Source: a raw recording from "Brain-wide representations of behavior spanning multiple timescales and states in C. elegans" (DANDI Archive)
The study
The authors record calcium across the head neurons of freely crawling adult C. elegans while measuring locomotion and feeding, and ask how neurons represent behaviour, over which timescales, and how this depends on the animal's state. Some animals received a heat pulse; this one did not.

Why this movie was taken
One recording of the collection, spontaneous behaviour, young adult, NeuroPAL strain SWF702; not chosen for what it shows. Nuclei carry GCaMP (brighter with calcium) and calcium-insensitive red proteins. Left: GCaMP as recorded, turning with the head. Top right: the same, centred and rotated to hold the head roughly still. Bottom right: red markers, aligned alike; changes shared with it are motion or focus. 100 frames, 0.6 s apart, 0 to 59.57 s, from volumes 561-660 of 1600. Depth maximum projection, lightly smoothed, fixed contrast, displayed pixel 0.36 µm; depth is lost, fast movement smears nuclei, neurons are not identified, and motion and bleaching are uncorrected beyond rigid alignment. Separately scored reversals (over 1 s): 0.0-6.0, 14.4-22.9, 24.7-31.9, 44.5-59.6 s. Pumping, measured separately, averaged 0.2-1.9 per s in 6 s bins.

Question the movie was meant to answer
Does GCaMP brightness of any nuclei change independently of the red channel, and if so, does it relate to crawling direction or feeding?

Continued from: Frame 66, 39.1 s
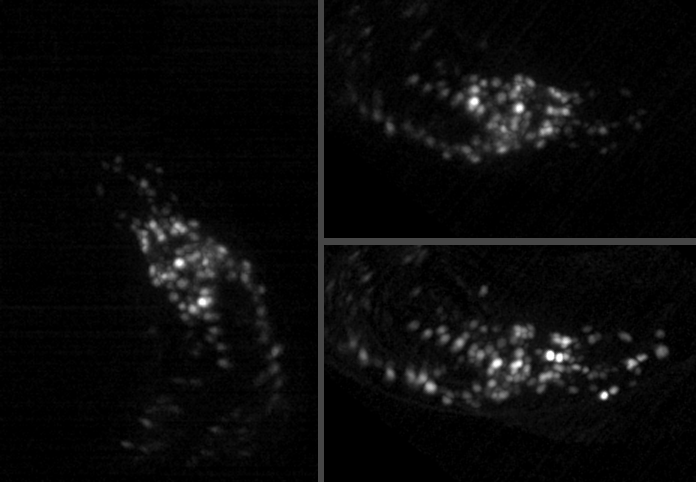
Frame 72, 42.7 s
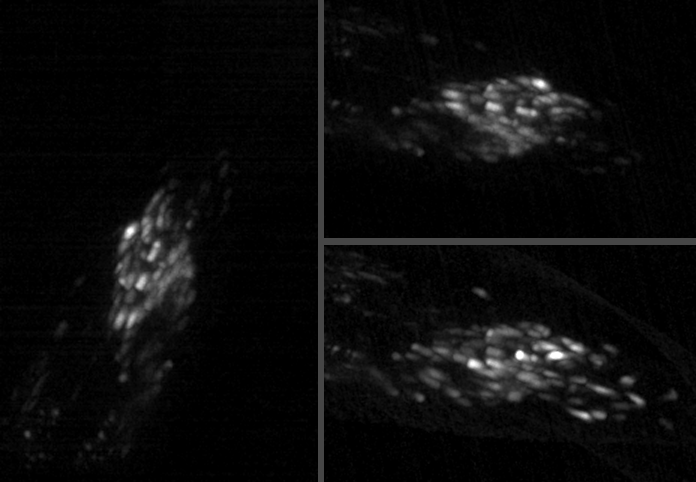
The worm is crawling forward and alternating its head bends. The head swings further dorsally to about 40.3 s, then back ventrally through roughly 80° by 42.1 s, presumably as ventral head and neck muscles take over from dorsal ones. Lengthwise streaking at 42.7 s fits fast travel along the body axis.

Two adjacent nuclei at the rear dorsal edge now stand out together in GCaMP from 39.7 to 42.1 s, with no matching red rise. They persist through both bend directions, which strengthens the forward-crawling link for what is probably the earlier rear dorsal pair.

A front dorsal-edge nucleus brightens from 40.9 s as the head swings ventrally, and is the brightest by 42.7 s. Its GCaMP more than doubles while its red rises by about half, so only part of the change can be calcium. A similar group brightened at 11–14 s, also during forward crawling, so direction and head bending both remain possible. The usual mid-ganglia nucleus loses its lead even in the sharp 42.1 s frame, but its red has faded in proportion, so no calcium dip is shown. No ventral-edge nucleus is brilliant, and feeding remains unresolved.

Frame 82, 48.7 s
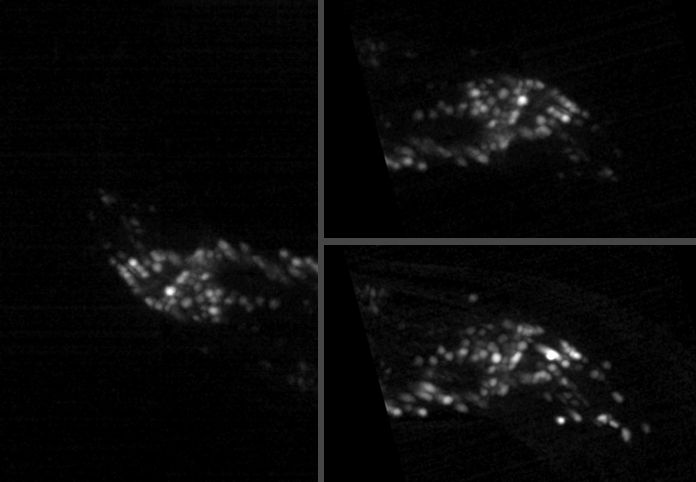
The worm has switched to its fourth scored reversal (44.5 s) and is backing along a curved track. After a brief ventral swing of the head around 45.7 s, trunk and head turn together through more than 90° by 48.7 s, with the neck holding a ventrally concave arch. Ventral neck muscles are probably shortened while the head is drawn along behind the trunk.

The rear dorsal pair is still visible at 43.9 s but had already lost about a third of its GCaMP by 43.3 s, over a second before the scored reversal. In one member red did not fall, so its calcium probably declines as forward crawling slows, not as a response to reversing. That member keeps over half its peak brightness to 48.7 s, so the fall is incomplete. The front dorsal-edge nucleus loses prominence by 46.9 s despite the ventral arch, which weakens a simple head-bend reading.

The mid-ganglia nucleus regains its lead by 45.7 s, with red rising alongside, so its dip was geometric. No ventral-edge nucleus is brilliant 4 s into this reversal, as in the second, so any reversal-related rise in those cells is late or variable. Feeding remains unresolved.

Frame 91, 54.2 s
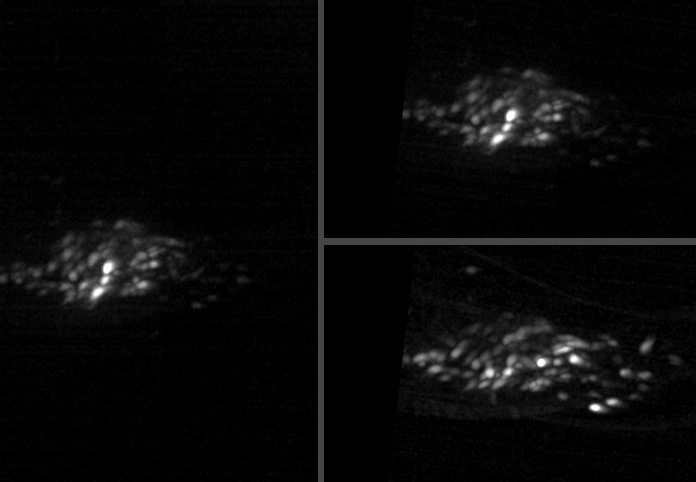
The worm is still in its fourth reversal and is pulling its head backward around a tight curve. The neck changes from ventrally to dorsally concave, with the presumed cord on the outer edge from 51.7 s. The head follows the trunk through roughly 165° between 50.5 and 54.2 s, then nearly straightens. Dorsal neck muscles have probably taken over as a bend arrives from behind.

A ventral-edge nucleus brightens in GCaMP from about 49.3 s, 5 s into the reversal. Its red rises too at first, but relative to red its GCaMP climbs steadily and has doubled by 54.2 s, when it is brilliant. This is probably the reversal-related cell again, with a variable delay. Bend alone explains it poorly, since the third reversal kept it bright during a ventral bend. The nucleus just ventral to the brightest one strengthens over the same seconds, as it did in the third reversal.

The residual rear dorsal signal fades by 51.7 s even in sharp frames, again supporting forward coding with slow decay. The mid-ganglia nucleus stays dominant, and feeding remains unresolved.

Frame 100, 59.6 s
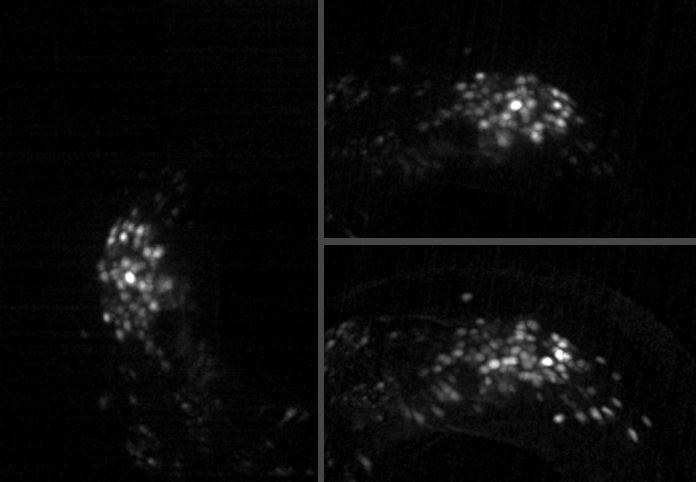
The worm is still in its fourth reversal, which is scored through to the end of this clip. It holds its head almost still from 55.4 to 56.6 s, then a ventral bend reaches the neck: the trunk angles ventrally by 57.8 s, and trunk, ganglia and nose form one ventrally concave arch by 59.6 s. Ventral muscles are probably taking over as the wave arrives from behind.

The ventral-edge nucleus is brilliant through the pause and at 57.8 s, then loses prominence by 59.0 s. Its red drops by about the same fraction, more than half, so it has probably moved out of clear view and its calcium may still be high. The ventral nuclei are hazy in both channels at 59.6 s, which fits.

The mid-ganglia nucleus dominates throughout, and the rear dorsal pair does not clearly recover, still consistent with forward coding. Overall, some GCaMP changes do seem independent of red and related to direction or turning; none can be tied to feeding.

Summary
Head neurons integrate internal state and sensory input, and motor neurons turn the result into muscle waves. Nuclear GCaMP reports their calcium, smoothed over about a second.

The worm starts in a reversal (to 6.0 s), bends its head ventrally, then crawls forward and turns dorsally (7.8–10.2 s). It reverses again at 14.4–22.9 s and 24.7–31.9 s. Bends often reach the neck after the trunk, as expected of tail-to-head waves. After the third reversal it folds into an omega-like bend, its head swinging about 220° ventrally by 36.7 s. It meets its own posterior body, then swings about 180° back dorsally by 39.7 s. The head then points within about 30° of its starting direction, so no lasting reorientation is shown. It crawls forward with alternating head bends and reverses from 44.5 s to the end.

A mid-ganglia nucleus usually dominates GCaMP in either direction, and its dips (13.8–22.3 and 42–45 s) are shared by red. A pair at the rear dorsal edge brightens during forward crawling and fades around reversal onset. A ventral-edge nucleus gains on red during the first, third and fourth reversals, but not clearly the second. A low-red nucleus just in front of the nerve ring lights up during the deep ventral turn. Identities were matched by eye.

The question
Yes for some nuclei, within limits. A red-bright reference nucleus keeps a steady GCaMP-to-red ratio (median 0.19 in reversals, 0.18 otherwise), so larger ratio changes are not explained by bleaching or general focus. The rear dorsal pair gives the best directional evidence: prominent at 9.0–14.4 and 39.1–42.1 s, dim in the first three reversals, and largely faded by 51.7 s in the fourth. With only two cycles, the link to forward crawling is probable, not proven. The ventral-edge nucleus climbs relative to red from 1.0 to 1.6 in the first reversal, 0.8 to 1.5 in the third and 0.7 to 1.4 in the fourth, and decays over about 8 s after the first and third. Its brightness at 10.2 s and its loss at 59.0 s are mostly shared by red. It is reversal-related in three of four cases. Fast movement (37.9–38.5 s) is mostly unreadable. Feeding is not answered: pumps are not visible, and 6 s averages cannot be aligned with these changes.

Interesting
1. The low-red nucleus in front of the nerve ring rises at 33.7–37.3 s, to three or four times its red signal, and is lost from view as the head swings back. A probable match is moderately bright in the ventral bends at 6.0–6.6 and 17–24 s. It may drive or monitor ventral head bending, as RIV or a ventral head motor neuron would. Confidence is moderate that the rise is calcium, low for identity. NeuroPAL identification, then silencing the cell, would test it.

2. The ventral-edge nucleus rises at once in the third reversal, after about 5 s in the fourth and not clearly in the second, which included a near stop. It may combine reversal with bend, speed or internal state. Confidence is moderate for variability, low for cause. Modelling tracked, red-corrected traces against velocity and head curvature would separate these.

3. The rear dorsal pair appears about 3 s after the first reversal but only about 7 s after the third. It starts to dim about a second before the second and fourth reversals, and its residue lasts about 7 s into the fourth. It may follow forward speed with slow decay. Confidence is low, because blur hides the rises. Aligning traces to speed over many reversals, and comparing cytoplasmic with nuclear GCaMP, would separate neural memory from slow nuclear calcium.

